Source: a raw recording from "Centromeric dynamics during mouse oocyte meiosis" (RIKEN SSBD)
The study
Confocal time-lapses of mouse oocytes in meiosis, on SUMO, PIAS ligases (SUMO ligases), Sgo2 and PP2A at centromeres, and on centromeric cohesion.

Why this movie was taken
It is one of eight listed recordings, four with a fusion whose Rec8 fragment is, by its name, cleavable and four with a non-cleavable version (nc). This oocyte expresses the cleavable one, mNeonGreen-PIAS(dn)-Rec8f-CENP-C: dominant-negative PIAS tethered to kinetochores. Rec8 is a meiotic cohesin subunit that separase can cut. Left panel: green is mNeonGreen on the fusion, magenta is H2B-mCherry (chromosomes), as a maximum projection of 10 planes 2.6 µm apart, so depth is lost and planes are widely spaced. Right panel: transmitted light, middle plane only. 146 frames, about 6.02 min apart, 0 to 873 min; 0.119 µm per pixel, 30 µm field. The starting stage is not recorded and no treatment time is given. Eleven frames are missing and black. Whole-field jumps are probably the microscope re-centring. Images are smoothed, gamma 0.8, with fixed contrast per channel, so a weak channel may be mostly background; bleaching is uncorrected. It was not selected for what it shows.

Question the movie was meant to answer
Where is the tethered fusion over time, and how do the chromosomes behave in an oocyte expressing it? (Inferred from the record.)

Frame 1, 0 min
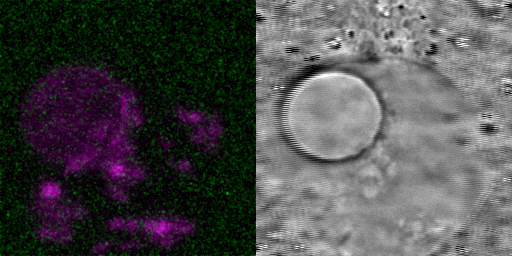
This mouse oocyte is still in prophase I arrest, with its nucleus, the germinal vesicle, intact. In transmitted light the large spherical nucleolus sits inside smooth nucleoplasm, and a curved nuclear boundary separates that from granular cytoplasm. H2B-mCherry shows decondensed chromatin in several separate territories; one lies along the nucleolar flank, and the brighter foci are probably clustered pericentromeric heterochromatin. Chromatin does not form an obvious complete ring around the nucleolus, though a projection of widely spaced planes could hide one. The faint H2B signal over the nucleolus may be free histone within it or chromatin on its surface.

When arrest ends, Cdk1 activity normally dismantles the envelope, the chromosomes condense into bivalents and a spindle assembles. Separase then cuts Rec8 along the arms so that homologs part, while Sgo2-PP2A shields centromeric Rec8 to hold sister chromatids together until meiosis II. The fusion uses CENP-C to bring dominant-negative PIAS to kinetochores, testing local SUMO ligation there; its Rec8 linker should let separase release the PIAS-bearing part.

No mNeonGreen foci rise above the speckled background, so the fusion is not detectably enriched at centromeres yet. It may be scarce, still being made, or too dim for this display.

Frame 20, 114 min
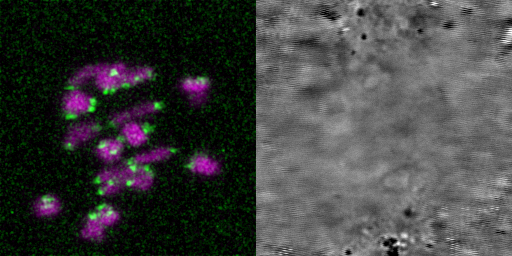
The oocyte has resumed meiosis and reached prometaphase I. The germinal vesicle breaks down within the first 18 min, as both its boundary and the large nucleolus are lost, probably dismantled by rising Cdk1 activity. The chromatin gathers, compacts by 36 min, then resolves into separate bivalents by 78 min.

The fusion is now clearly at kinetochores: faint mNeonGreen foci at 18 min are bright by 36 min. New synthesis, nuclear entry after envelope breakdown and centromere compaction could all contribute. Because mNeonGreen sits on the PIAS side of the Rec8 linker, its retention suggests that much of the linker is uncut, as expected before separase activation.

By 78 to 114 min, several bivalents are rods with foci at opposite ends. Mouse centromeres are near-terminal, so homologous kinetochores are probably being pulled apart by the unlabelled spindle while arm cohesion and chiasmata resist. The rods share a rough axis, but bivalents remain scattered, with no metaphase plate yet.

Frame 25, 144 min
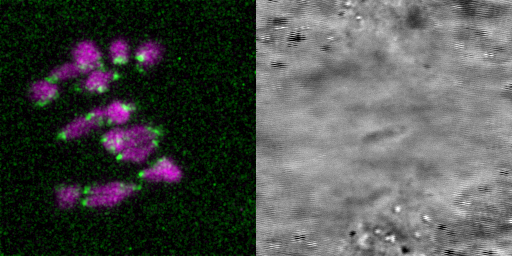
Bivalents are congressing, so the oocyte remains in prometaphase I while its probable spindle axis becomes clearer. The outliers close in on the main group: two reach its edge between 126 and 132 min, and a third draws near its far end by 138 min. Their kinetochore foci often lie on the side facing the group, so kinetochore motors or microtubule pulling probably draw them inward, although rotation in a projection could contribute to the apparent approach.

Several central bivalents stay rod-shaped and roughly parallel, with mNeonGreen foci at opposite ends, consistent with bipolar tension resisted by chiasmata and arm cohesion. Others remain round or have visible foci on one side only. These may not be bi-oriented, or may simply be viewed end-on. By 144 min the group is a loose, oblique array rather than a compact plate.

The fusion persists at kinetochores and no homologs clearly part, giving no sign of separase activation. One oocyte without a control cannot show whether tethered PIAS(dn) affects congression.

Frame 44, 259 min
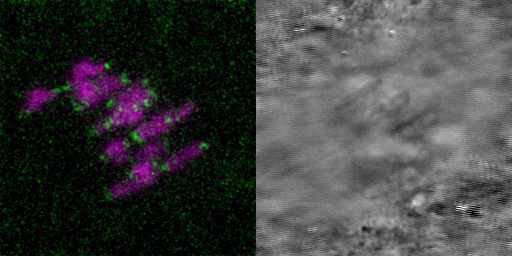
The oocyte builds a metaphase-like array but does not hold every bivalent in it, so alignment remains incomplete. Bivalents that had closed in stand apart again by 169 to 175 min, one on each side of the group; one rejoins by 181 min, and the rounder one stays out through 187 min and joins by 199 min, when many form parallel rods with kinetochore foci along both sides. This strengthens the case for widespread bi-orientation, and aligned streaks in transmitted light from 223 min fit a spindle along the same axis. The longest line at 223 min has a focus midway along it, so it is probably two bivalents end to end rather than one under unusual tension.

One bivalent lies poleward of the array at 205 min, and from 223 min another sits toward the opposite pole, still outside at 259 min. Attachments may be unstable or forces unbalanced; attachment correction is normal in oocytes, so this cannot be assigned to PIAS(dn).

Fusion foci lose about a third of their contrast between 193 and 235 min and stay weaker at 259 min, while H2B dims only slightly. Bleaching, turnover or depth could explain this. Separase cleavage is unlikely, because homologs have not separated and oocytes with the non-cleavable linker also dim during meiosis I.

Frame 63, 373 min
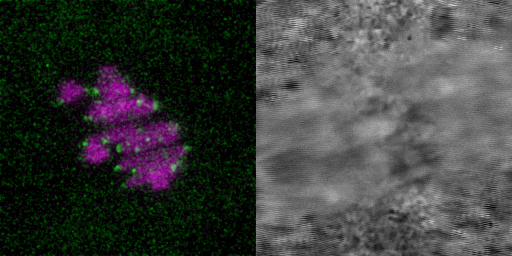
The oocyte stays in metaphase-like meiosis I, drawing its array together without holding every bivalent at the equator. Several bivalents lie toward one pole from 277 to 313 min, but by 337 min most have joined a more compact band of parallel rods. The band crosses a granule-poor zone in transmitted light that probably contains the spindle. By 373 min one bivalent again lies poleward, with a focus facing the array, and another rounded one sits at the same side's edge. Unstable attachments or incomplete bi-orientation could explain this, although identities cannot be followed securely through the crowded projection. The longest rod at 277 min also has a focus midway along it, so it too is probably two bivalents end to end.

Fusion foci remain distinct at kinetochores through 373 min but do not regain their early brightness; their contrast holds at about two thirds of the prometaphase I level. The earlier decline was therefore lasting, but it stopped rather than continuing toward loss. Bleaching balanced by new fusion, or slow turnover, would fit. Homologs have not parted, so there is still no sign of separase activation.

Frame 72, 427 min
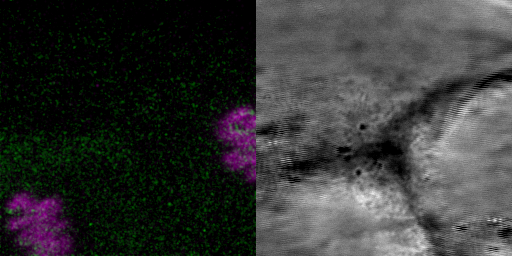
The oocyte passes from metaphase I to anaphase I, and separase has evidently been activated. The poleward bivalent still stands off at 397 min but seems to be back in the array at 409 min, and by 415 min the still-joined homologs form their tightest array so far. Six minutes later they are two sets about 20 µm apart, with a few chromosomes trailing and none stranded midway. Loss of arm Rec8 probably released the chiasmata, letting the spindle pull homologs apart.

By 427 min each set is compact and the gap wider. A boundary in transmitted light now runs between them, and the set at the field edge lies in a rounded compartment, so a furrow is probably pinching off the first polar body.

mNeonGreen foci are much weaker on one set than on the other at 421 min. H2B on the weak set is dimmer too, so that set probably lies deeper or out of focus. Some linker cleavage could add to this, but foci also dim around anaphase I in oocytes with the non-cleavable linker, so the change does not report separase. Tethered PIAS(dn) did not prevent homolog separation here.

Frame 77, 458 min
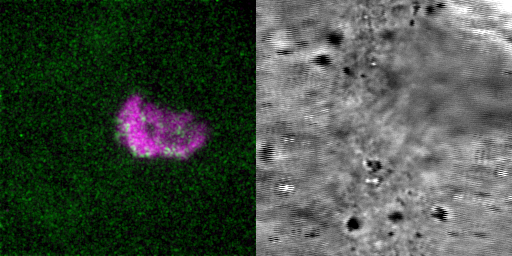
The oocyte is leaving anaphase I, gathering the homologs it has probably retained into one compact mass. The tracked set appears to be the one opposite the rounded compartment, so the presumed polar-body set is now out of view. Its chromosomes bend into a crescent by 440 min, with one rod projecting at the end, then pack together by 458 min. H2B stays dense and no nucleus re-forms, consistent with oocytes normally entering meiosis II without an interphase. No second metaphase plate is visible.

At 440 and 446 min, fusion foci line the convex side, away from the partner set. Kinetochores therefore still face the original spindle pole, with arms behind, as poleward pulling would leave them.

Foci persist about 40 min after homologs parted, so fusion loss is at least incomplete. Oocytes with the non-cleavable linker keep a similar share of their signal at this stage, so persistence alone cannot show whether Sgo2-PP2A shields the linker, cleavage is partial or new fusion loads. From 440 to 446 min foci, cytoplasmic mNeonGreen and H2B all brighten together, so the set probably moved into better focus or to a shallower depth.

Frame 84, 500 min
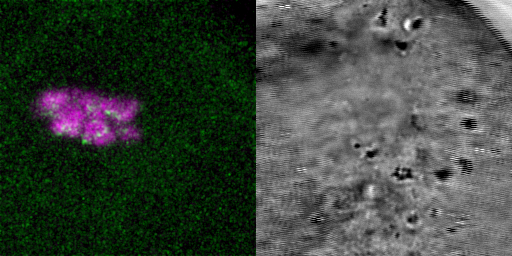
The oocyte has probably entered meiosis II and is starting to reorganise its retained chromosomes on a new spindle. The compact crescent keeps its shape through 464 min, then straightens from 482 min into a band about 12 µm long. By 500 min chromosome ends project from it and a gap opens at one end, so the packed mass is loosening. H2B stays dense and no nucleus re-forms, which strengthens the case for direct passage into meiosis II.

Fusion foci still favour the formerly convex side at 482 min but are scattered through the band by 488 min, and several form a short row inside it at 494 min. Kinetochores are probably losing their shared anaphase I orientation as microtubules from both sides capture them, although rotation in projection could also redistribute the foci. A granule-poor zone around the band may hold the spindle, but sister bi-orientation cannot be read yet.

Foci persist about 80 min after homologs parted, so sustained retention or reloading of the fusion remains likely.

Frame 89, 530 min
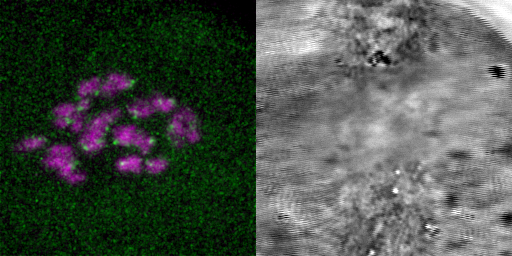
The oocyte is in prometaphase II, and the retained chromosomes rapidly unpack from their compact band. Gaps open at 506 min, separate bodies appear by 512 min, and by 530 min the H2B-positive chromosomes spread over about 22 µm with no equator. The brief split into two groups at 524 min is not anaphase II, because chromosomes occupy the gap six minutes later. Microtubules capturing kinetochores from different directions probably drive the spread; a wide granule-poor zone around the chromosomes may hold that unlabelled spindle.

Fusion foci cluster between neighbouring chromosomes at 506 to 512 min, then become smaller and more separate, many at chromosome ends by 530 min. Some elongated bodies carry foci at opposite ends, which could be two adjacent dyads or sisters losing centromeric cohesion. The scatter itself is probably ordinary prometaphase II: normal mouse oocytes individualise their chromosomes about 80 min after anaphase I begins and let some move up to 15 µm from the centre (PMC6680117), and oocytes with either version of the fusion spread at a similar stage. Foci persist nearly 110 min after homologs parted, so the fusion is still retained or reloaded.

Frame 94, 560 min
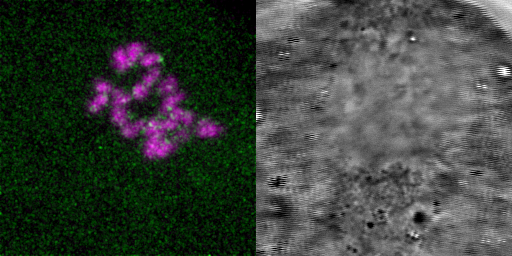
The oocyte remains in prometaphase II, but its chromosomes stop scattering and organise around a shared centre. They still lie in loose groups at 536 and 542 min, then by 548 min border an H2B-free hollow. The spread falls from about 22 to 16 µm by 560 min, and the hollow shrinks as chromosomes crowd it. One distant chromosome draws in by 554 min, while another stays outside on the opposite side.

At 548 to 554 min many fusion foci face the hollow, with arms outward. Kinetochores are therefore probably engaging a central bundle of spindle microtubules seen roughly end-on, like the chromosome belt described in mouse meiosis I. A rosette around a single pole would look similar, and the spindle is unlabelled within the persistent granule-poor zone.

Foci are fainter in places but persist nearly 140 min after homologs parted. Sister cohesion remains unresolved: clustered chromosomes neither confirm nor exclude separated chromatids.

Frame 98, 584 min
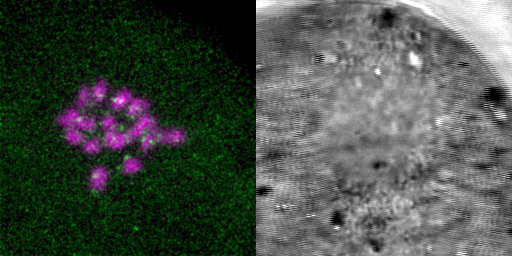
The oocyte remains in prometaphase II, still sorting its chromosomes around a shared centre without forming a plate. The distant chromosome that stayed outside reaches the group's edge by 572 min and points inward as a rod. By 578 min a fusion focus marks its inner end, so its kinetochore probably led it in, by motor transport or microtubule pulling. Two others stand apart on another side by 584 min, one with a focus facing the group, so capture or force balance is still unsettled.

The hollow breaks up as chromosomes appear within it from 566 min. This weakens the simple end-on belt reading, although projection could place chromosomes from another depth there.

From 572 to 584 min about 15 to 19 H2B bodies can be distinguished, most clearly at 578 min. That fits 20 mostly intact dyads better than 40 dispersed chromatids, weakening the earlier suggestion of widespread premature sister separation, but overlap hides some bodies and sisters lying close together would count as one. Foci persist about 160 min after homologs parted.

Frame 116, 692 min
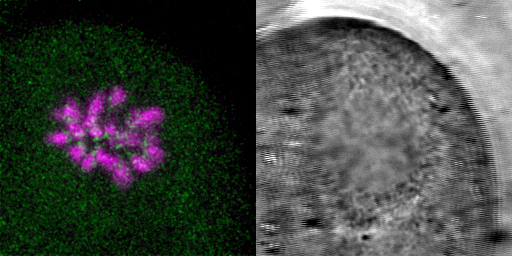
The oocyte stays in meiosis II without anaphase, now holding its chromosomes in one bounded group rather than letting them scatter. The two that stood apart join by 602 min. One reappears at the margin at 620 min and lies at the edge by 638 min, after which none stands clearly off. The group reshapes repeatedly but remains about 14 µm wide, so attachments are probably still adjusting around a shared spindle.

By 692 min several chromosomes radiate outward as rods, with many fusion foci toward the interior. This partly revives the end-on reading, because a metaphase II plate seen along the spindle axis could look like this, centrally placed chromosomes included. A monopolar rosette or persistent misalignment would also fit. The surrounding granule-poor zone is roundish, compatible with an end-on spindle but not decisive.

About 20 H2B bodies at 638 min again favour mostly intact dyads. Fusion foci, though weak, persist about 270 min after homologs parted, so kinetochores still retain or reload it.

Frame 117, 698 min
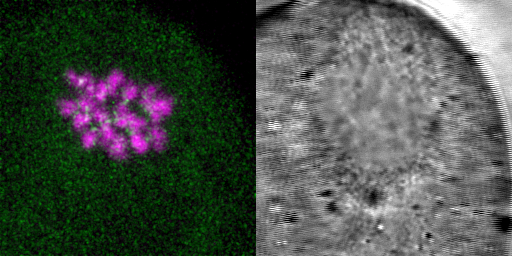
The oocyte remains in meiosis II without anaphase, its chromosomes shifting within one bounded group. The group is still about 14 µm across, and the granule-poor zone that probably holds the spindle still surrounds it. In these six minutes the outward-pointing rods of 692 min give way to rounder H2B bodies packed more evenly, with small gaps between them. The chromosomes may be tilting relative to the view or adjusting their attachments. The radial pattern was therefore short-lived or dependent on viewing angle, so it is weak evidence for a fixed rosette around one pole. A metaphase II plate seen roughly end-on remains possible.

One chromosome now projects from a corner of the group with a fusion focus near its inner end, so its kinetochore probably still faces the others. Other weak foci lie between chromosomes in the interior, showing that the fusion persists about 275 min after homologs parted. Sister cohesion still cannot be judged.

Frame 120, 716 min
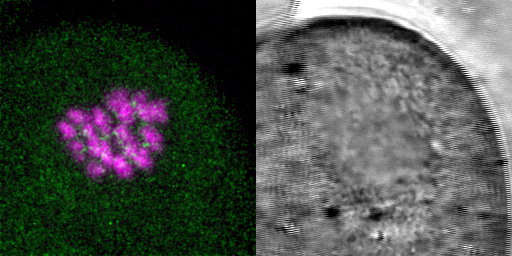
The oocyte remains in meiosis II without anaphase, holding its chromosomes in a bounded group while they keep shifting locally. The chromosome projecting from the corner appears to rejoin the group by 704 min, and none stands clearly apart afterwards, so attachments or motors probably still pull outliers inward, although tilt could mimic this. The group stays about 13 to 14 by 11 µm as its internal gaps move and a notch opens in one edge by 716 min. This broad, persistent outline inside the granule-poor zone fits a plate seen roughly end-on, but a monopolar arrangement is not excluded.

Mouse oocytes normally stop at metaphase II because Emi2 restrains APC/C, keeping separase inhibited until fertilisation. A similar hold is plausible here, and the absence of anaphase alone does not implicate PIAS(dn).

Weak fusion foci still border the interior gaps, often on the inner sides of chromosomes, nearly 300 min after homologs parted. Paired sisters cannot be resolved, so centromeric cohesion remains untested.

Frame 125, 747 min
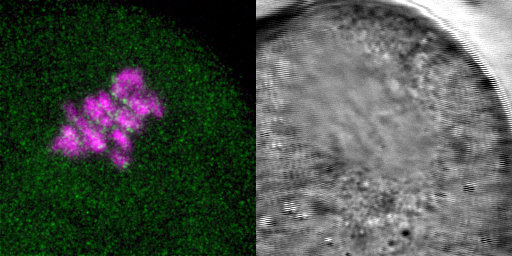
The oocyte remains in meiosis II, and its chromosomes now look like a loose metaphase II plate seen from the side. The broad group of 722 min narrows across a gap in the recording into an oblique band by 741 min, still about 14 µm long but only about 7 µm wide through most of its length. By 747 min the granule-poor zone is larger and carries fine streaks, probably spindle fibres, running across the band. Several H2B rods lie along the same direction.

This strengthens the end-on plate reading and weakens the monopolar one. Spindle or whole-oocyte rotation probably exposed the edge, since the long dimension hardly changes, although some congression could also have narrowed it.

Alignment is still imperfect: one chromosome protrudes poleward from the band at both times. The chromosomes do not form two poleward sets, so anaphase II has not begun. Fusion foci stay within the band with nearly unchanged contrast from 722 to 747 min, so the turn of the plate brings no loss of fusion.

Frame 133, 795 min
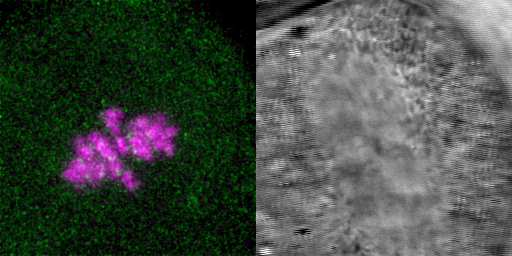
The oocyte remains in meiosis II with an imperfect plate and no anaphase. The chromosome protruding poleward at 747 min separates from the band by 753 min and is still apart at 783 min, then lies at its edge at 789 and 795 min. Weak mNeonGreen at its outer end at 747 and 771 min hints that its kinetochore is pulled mainly toward the nearer pole, so a mono-oriented dyad undergoing attachment correction is plausible. A single chromatid could look similar.

The band stays about 14 µm long but is reshaped repeatedly. By 795 min the chromosomes form two clusters joined by a narrow line, while another protrudes on the opposite side. The clusters part along the plate rather than along the axis suggested by the granule-poor zone, so this is probably lateral rearrangement or tilt, not sister segregation.

Fusion foci are clear between chromosomes at 789 min and weak at 795 min, about 375 min after homologs parted. Sister cohesion remains unresolved.

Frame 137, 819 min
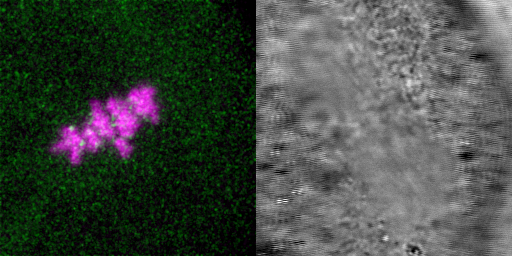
The oocyte remains in meiosis II, and its chromosomes now form a tighter metaphase II plate. The two clusters of 795 min rejoin as one band by 801 min, and the chromosome that stood off toward one pole is no longer distinct from it. This supports lateral rearrangement or tilt rather than sister segregation. By 819 min the band is still about 14 µm long but only about 5 µm wide over much of its length. A granule-poor zone reaches out on both sides of it, most clearly at 813 min, as expected for a bipolar spindle seen from the side. Congression and a more edge-on view could both narrow the plate.

Alignment is still imperfect. A faint chromosome trails from one end at 807 min, and a rod protrudes poleward at 813 and 819 min. A fusion focus marks its outer tip at 813 min, so its kinetochore may be pulled toward the nearer pole, but none is clear there at 819 min. Other foci remain within the band nearly 400 min after homologs parted, and there is no anaphase II.

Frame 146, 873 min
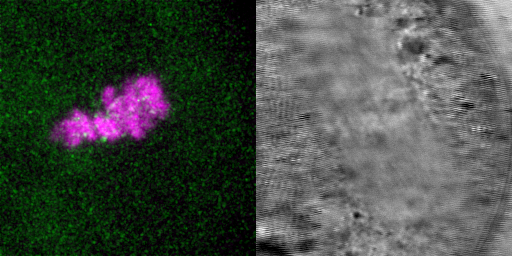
The oocyte remains in meiosis II to the end of the recording, about 450 min after homologs parted, with its chromosomes held on a shifting plate. Through 843 min they form an oblique band about 14 µm long. Granule-poor zones lie on both sides of it, strengthening the case for a bipolar spindle seen from the side. By 855 min chromosomes bulge toward both poles, then draw closer again by 867 min; at 873 min one end is narrow and the other broad. Attachment adjustment and spindle tilt could both reshape the plate. No two poleward sets form, consistent with metaphase II arrest, although the arrest itself was not tested.

The protruding rod has a bright fusion focus near its base at 831 min, so it may be an arm extending outward from a kinetochore in the plate. This weakens the earlier suggestion of poleward pulling at its tip.

Weak foci persist at 873 min, so some fusion is still retained or reloaded. PIAS(dn) did not block the first division here; without anaphase II or a control, its effect on sister cohesion remains unresolved.

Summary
The oocyte began in prophase I with an intact germinal vesicle, which broke down by 18 min. Chromatin condensed into bivalents by 78 min. Kinetochores, probably pulled by an unlabelled spindle, drew the bivalents into an imperfect metaphase I array (199 to 415 min), with chiasmata and arm cohesion resisting. An outlying bivalent stood off as late as 397 min, and the array was tightest at 415 min. Between 415 and 421 min homologs parted, as expected when separase cuts arm Rec8, and a polar body probably formed.

The retained chromosomes packed together by 458 min without re-forming a nucleus, then spread over about 22 µm by 530 min. They regrouped around a shared centre by 560 min and lay in a broad group until about 722 min. From 741 min they formed a band probably representing a metaphase II plate, narrowest (about 5 µm) from 819 to 843 min. The plate kept shifting, without anaphase II, to 873 min. This fits normal metaphase II arrest, though arrest was not tested.

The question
The movie answers this partly. Localisation is fairly clear: fusion foci appear faintly at 18 min, are bright at kinetochores by 36 min, mark opposite ends of bivalents at 78 to 373 min, and persist more weakly after anaphase I (440, 716 and 873 min). Their contrast falls by about a third between 193 and 235 min, well before homologs part, and does not recover before anaphase I. Rec8-linker cleavage cannot be read from this: three oocytes with the non-cleavable version also dim during meiosis I and around anaphase I, and bleaching, depth and chromosome packing all contribute.

Chromosomes congress imperfectly, homologs separate (415 to 421 min), and meiosis II chromosomes scatter and regroup (530 to 747 min). Tethered PIAS(dn) did not block the first division here. In other work PIAS is needed to maintain pericentromeric cohesion after anaphase I (PMC12436617), so the informative comparison is sister cohesion in meiosis II, which this projection cannot resolve. Effects on SUMO and alignment also remain unknown without an oocyte lacking the fusion.

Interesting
1. Fusion foci remain about 450 min after homologs part. Sgo2-PP2A may protect the linker, cleavage may be partial, or new fusion may load. Persistence is fairly certain; the cause is not, and the cleavable and non-cleavable oocytes compared here keep overlapping shares of their signal 20 to 80 min after anaphase I (about 60 to 86% and 66 to 75%). Photobleaching the foci before and after anaphase, blocking translation, and measuring both fusions in full stacks, with and without Sgo2, would separate these.

2. Cytoplasmic mNeonGreen haze about doubles after anaphase I and is well above the outside at 716 min. It could be newly made soluble fusion, cleaved product, autofluorescence or a shallower imaging depth; H2B brightens at the same moment (440 to 446 min). The contrast is clear, its source uncertain. Haze also rises late in oocytes with the non-cleavable linker, so cleavage is not required for it. Uninjected oocytes and depth-matched measurements across anaphase I would test this.

3. Meiosis II chromosomes scatter widely, and one stands off from 753 to 783 min. Normal mouse oocytes also disperse chromosomes in prometaphase II (PMC6680117), and oocytes with either fusion spread about 95 to 130 min after homologs part, so ordinary attachment is the likeliest reading; slow bi-orientation or a prematurely separated chromatid remains possible. Counts up to about 20 bodies favour mostly intact dyads, with moderate confidence. Labelled microtubules, denser planes and chromosome spreads, with control oocytes, would distinguish these.

